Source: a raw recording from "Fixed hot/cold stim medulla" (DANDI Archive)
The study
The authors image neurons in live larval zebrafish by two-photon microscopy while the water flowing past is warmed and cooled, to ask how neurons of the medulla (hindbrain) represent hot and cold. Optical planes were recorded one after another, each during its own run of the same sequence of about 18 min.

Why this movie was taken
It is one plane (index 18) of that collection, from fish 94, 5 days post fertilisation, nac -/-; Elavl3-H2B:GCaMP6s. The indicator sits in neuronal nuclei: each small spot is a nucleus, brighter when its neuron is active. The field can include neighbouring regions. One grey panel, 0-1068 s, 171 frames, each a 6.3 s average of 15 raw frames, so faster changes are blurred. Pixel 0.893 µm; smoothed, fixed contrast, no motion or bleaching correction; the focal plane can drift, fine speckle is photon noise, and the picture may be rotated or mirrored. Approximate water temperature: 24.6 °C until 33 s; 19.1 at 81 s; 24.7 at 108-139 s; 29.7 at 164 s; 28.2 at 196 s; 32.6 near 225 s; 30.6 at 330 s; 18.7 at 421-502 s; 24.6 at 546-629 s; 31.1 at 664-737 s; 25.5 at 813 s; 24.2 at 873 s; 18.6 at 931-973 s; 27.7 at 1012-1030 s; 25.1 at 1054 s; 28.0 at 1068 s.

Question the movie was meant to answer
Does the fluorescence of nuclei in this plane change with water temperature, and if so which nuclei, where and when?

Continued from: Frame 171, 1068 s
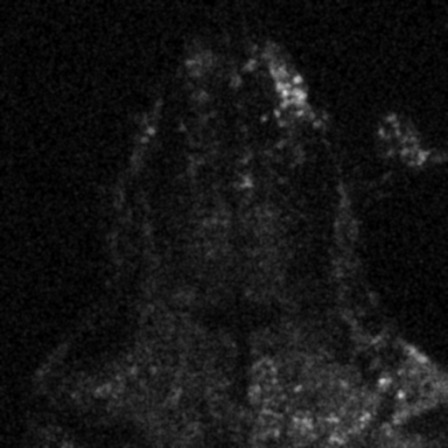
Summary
Nuclear GCaMP6s follows the calcium that enters neurons when they fire, with a lag of seconds. In other larval studies, trigeminal afferents sense water temperature and pass it to hindbrain neurons that report its level or change.

Here a midline pair of neuron groups gained signal in all three coolings, about tenfold on the brighter side, with similar peaks (75-82 s, 402 s, 924-930 s). In the second and third coolings it fell by about half as the cold set in, then partly persisted, and it sank into haze during each rewarming (82-101 s, 515-547 s, 980-993 s). The lateral edge of the wide region also rose with cooling but lasted less well, as neurons driven by falling temperature or adapting to cold would behave. A lateral-strip nucleus peaked later, once the water was coldest.

Heating brought brief gains in wide-end nuclei and in one oval-cluster nucleus (151-176 s, 214-226 s, 653-678 s, 999-1018 s), which faded in hot water. The bright lobe gained as heat declined (327-346 s, 754-798 s). Two wide-region nuclei burst together only in hot water (239-251 s, 289-295 s, 697-710 s). The brain also slid by up to about 7 µm along its long axis as temperature changed, and moved through focus.

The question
Yes for some nuclei. Fluorescence changes with temperature most convincingly in the midline pair, bright in cold and low at 220 s and 1068 s in warmer water. Between 898 and 924 s the bar rose more than sixfold while the oval cluster, lobe and strip nuclei kept their places, so focus is a weak explanation. However, the pair was already visible at 0 s in 24.6 °C water, yet low at 547-629 s near the same temperature, and it fell in steady cold, so temperature level alone does not set its signal. Cooling can also alter indicator brightness and calcium clearance, but not enough to explain this alone: in another plane of this fish, run through the same sequence, about a quarter of the tissue brightened with warmth instead. The oval-cluster nucleus is a fair heat-driven candidate. Two midline nuclei on the dimmer side, lit in rapid warming (101-113 s, 144-151 s, 993 s), remain unproven, because they coincide with movement.

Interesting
1. The midline pair has transient and lasting components (402-509 s, 924-980 s), and the bar even regains about a quarter of its signal late in the third hold. It could combine neurons reporting cooling rate and cold level, or neurons that adapt incompletely. Confidence is moderate. Volumetric imaging with a calcium-insensitive nuclear marker, during steps and ramps to the same temperature, would separate these.

2. In the oval cluster, a nucleus facing the brain flares in four heatings and fades within about 30 s in hot water, while a nucleus at its outer tip brightens as the water cools (82, 383, 804-810, 924-936 s). If this is a sensory ganglion, they could be adapting heat and cold afferents side by side. Confidence is moderate for the heat nucleus, because it brightened and faded while the outline stayed round, and lower for the cold one. A ganglion marker, repeated steps and TRP-channel mutants such as *trpv1*, which encodes a heat receptor in larval nociceptors (PMC12633415), would test this.

3. In the bright lobe, a medial-edge nucleus brightens as hot water cools (346, 798, 1043-1055 s), while an isolated neighbour tends to be bright during warming (101, 541-547, 999-1011 s). They could be oppositely tuned cells, perhaps linked by inhibition. Confidence is low, as focal movement repeats too. Motion-corrected volumes would test the tuning, and ablating either cell would test the link.

